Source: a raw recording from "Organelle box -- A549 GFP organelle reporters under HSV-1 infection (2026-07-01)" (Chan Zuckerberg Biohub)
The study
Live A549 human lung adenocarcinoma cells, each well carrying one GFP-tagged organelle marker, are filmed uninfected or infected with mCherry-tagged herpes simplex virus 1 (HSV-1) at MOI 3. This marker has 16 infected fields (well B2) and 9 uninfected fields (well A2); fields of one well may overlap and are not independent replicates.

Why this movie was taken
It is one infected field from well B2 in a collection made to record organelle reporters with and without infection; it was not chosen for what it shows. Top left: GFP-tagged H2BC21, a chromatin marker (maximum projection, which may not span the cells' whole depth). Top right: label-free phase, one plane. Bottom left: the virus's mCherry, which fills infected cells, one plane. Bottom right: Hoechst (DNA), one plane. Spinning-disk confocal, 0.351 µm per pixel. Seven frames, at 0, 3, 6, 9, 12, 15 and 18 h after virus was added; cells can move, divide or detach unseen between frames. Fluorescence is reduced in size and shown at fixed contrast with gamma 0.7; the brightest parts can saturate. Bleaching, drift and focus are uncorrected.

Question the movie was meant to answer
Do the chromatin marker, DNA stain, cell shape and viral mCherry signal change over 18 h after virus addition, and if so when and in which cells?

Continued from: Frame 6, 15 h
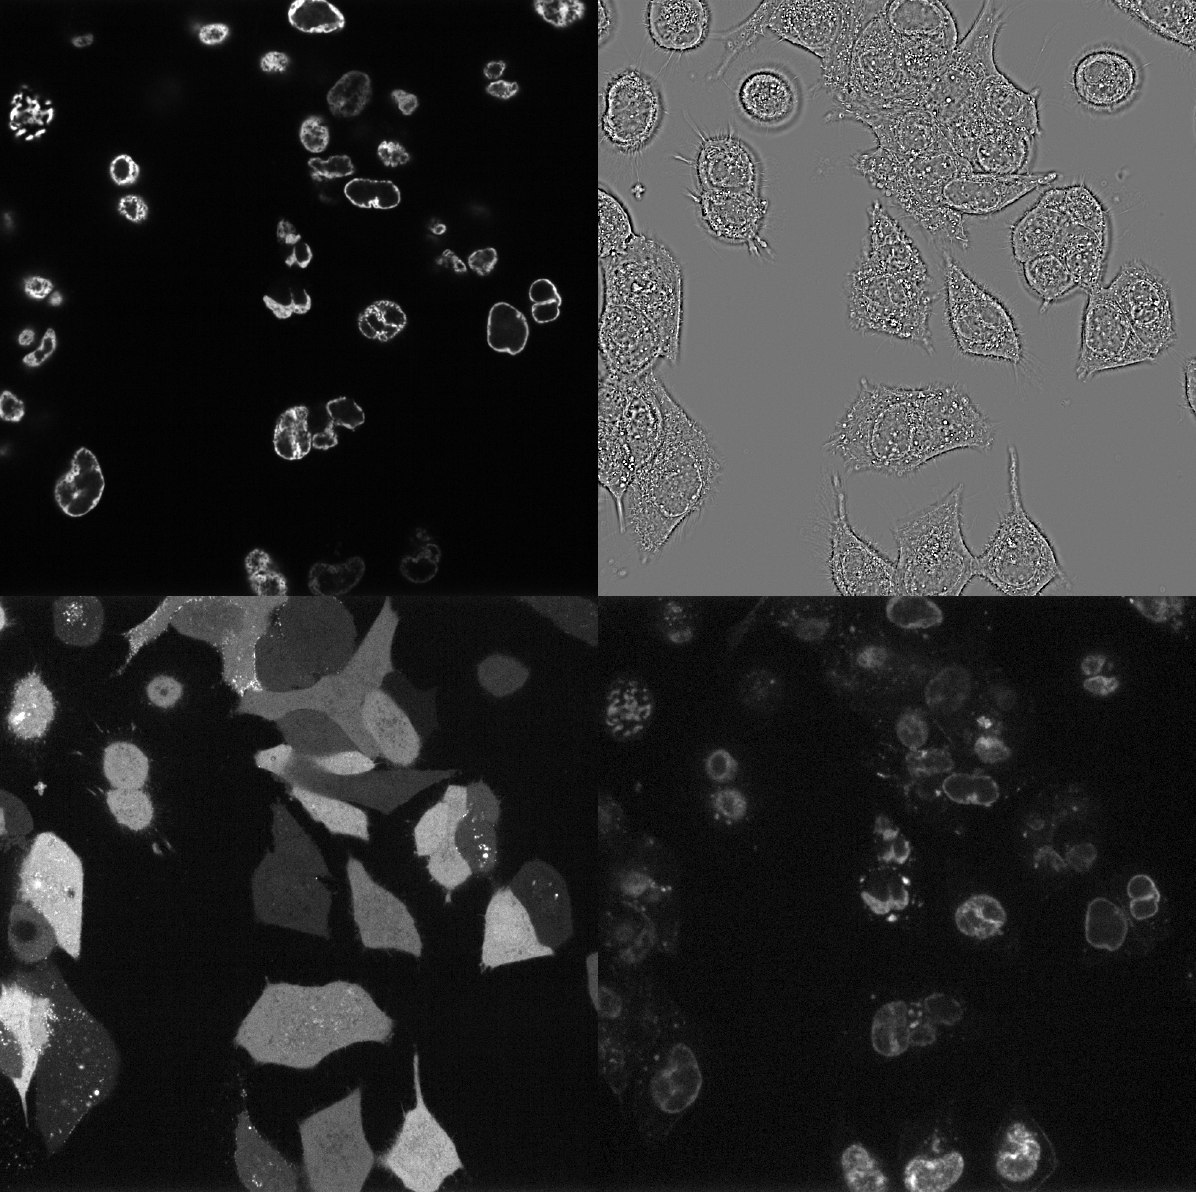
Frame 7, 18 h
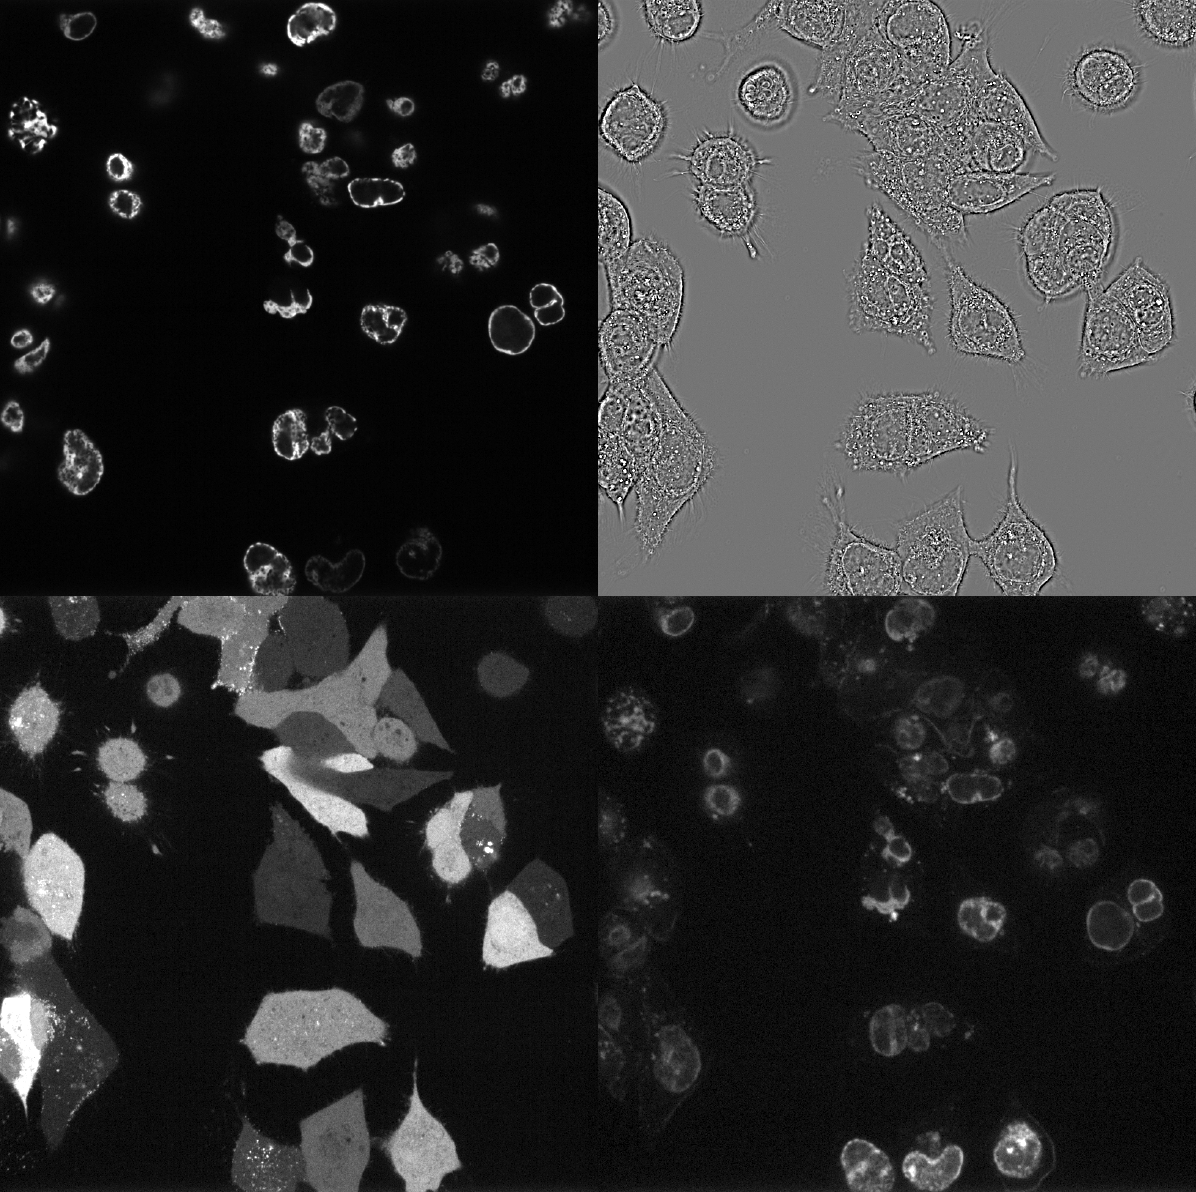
Infection is still advancing in late starters, while many established cells hold their late state. A dim cell at the upper island's right side shows the advance: its mCherry has risen more than twofold since 15 h, and its small nucleus now forms an H2B ring around a cavity. Cells at the left edge have brightened sharply as well.

Hollow chromatin is not a fixed end point. The bottom-edge cell, the lower spindle cell that was already a shell at 9 h and looked coarse and grainy at 12 and 15 h, again shows an H2B rim with inner strands, matched by Hoechst. The large lower-left nucleus has gone the other way, from an open shell to a more granular interior. Turning of the nucleus as these cells change shape, or real redistribution of chromatin, could explain both. The large hollow nucleus in the right-hand pair has become nearly circular, consistent with outward pressure or a weakened lamina.

The oval cell between island neighbours has contracted into a small sphere with mCherry-poor holes, perhaps vacuoles. Spots have multiplied in the bottom-edge cell but not in the upper-left round cell, so they are not a steady stage marker.

The central faint cells remain dim despite fragmented chromatin. Even rounded cells retain mCherry, so I see no clear lysis by 18 h.

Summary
HSV-1 delivers its genome to the host nucleus, expresses its genes there and, in other work, builds replication compartments that displace host chromatin (PMC6832731). Here, at 0 h the A549 cells lay flat, with mottled chromatin, visible nucleoli and no mCherry. By 3 h several had retracted or separated, many nuclei showed small round H2B-poor holes, and two cells had mCherry just above background. By 6 h mCherry clearly filled about eight cells, cell cover had fallen from 71% to 57% of the field, and one lower-island nucleus had large voids. By 9 h about 20 cells were clearly positive, and host chromatin had moved to the rim in about a third of nuclei, as H2B and Hoechst both showed. The large lower-left cell followed at 12 h, when nearly every cell had some reporter. From 15 to 18 h reporter kept rising in many cells, while chromatin took the form of shells, strands or patches, with some nuclei moving between them. Some cells rounded, others stayed spread, and none clearly lysed. Expanding replication compartments probably drove the hollowing, but they were not labelled.

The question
Yes, all four readouts change, in different cells at different times. Shape changes first (3 h), mCherry is just detectable in two cells at 3 h and clear by 6 h, and chromatin displacement appears in a few nuclei by 6 h and many by 9 h; Hoechst largely follows H2B. Late starters still change at 12–18 h. Comparison supports a link to infection: in two uninfected fields cells kept spreading, from about 65–73% to over 90% of the field, with mitotic figures still present in one at 18 h, no mCherry-filled cells and almost no hollow nuclei, while a second infected field retracted and hollowed on the same schedule. Infected and uninfected cells were in single separate wells, so a difference in handling cannot be fully excluded, especially for the 3 h retraction. Focus and nuclear height affect H2B and Hoechst intensity, so their distribution is firmer evidence than their brightness.

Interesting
1. Viral reporter level and nuclear stage are uncoupled. At 9 h the round right-hand cell already had shell-like chromatin with mCherry barely above background; by 12 h both nuclei of that pair were hollow though one cell was far brighter. Genome dose, promoter timing or reporter maturation could explain this. Confidence: high for the mismatch, low for cause. Test: label ICP8 and viral DNA, and track single cells across MOIs.

2. The central cell rounded at 6 h, appeared as two at 9 h, then shared one dim outline with chromatin fragments by 15 h. Matching mCherry and shared Hoechst specks suggest sister cells, but the H2B was unequal at 9 h and no division was seen; later fusion or overlap is possible. Confidence: low. Test: image every few minutes with membrane and tubulin markers.

3. Chromatin takes different forms: smooth shells in the right-hand pair, but dispersed patches in the left-edge cell from 15 h, and the lower spindle cell went from shell at 9 h to grainy at 12–15 h and back to a rim at 18 h. Compartments may merge in one and stay separate in another, nuclei may turn in view, or the patches may mark nuclear damage. Confidence: high for the patterns, low for meaning. Test: 3D imaging with ICP8, lamin and death markers.

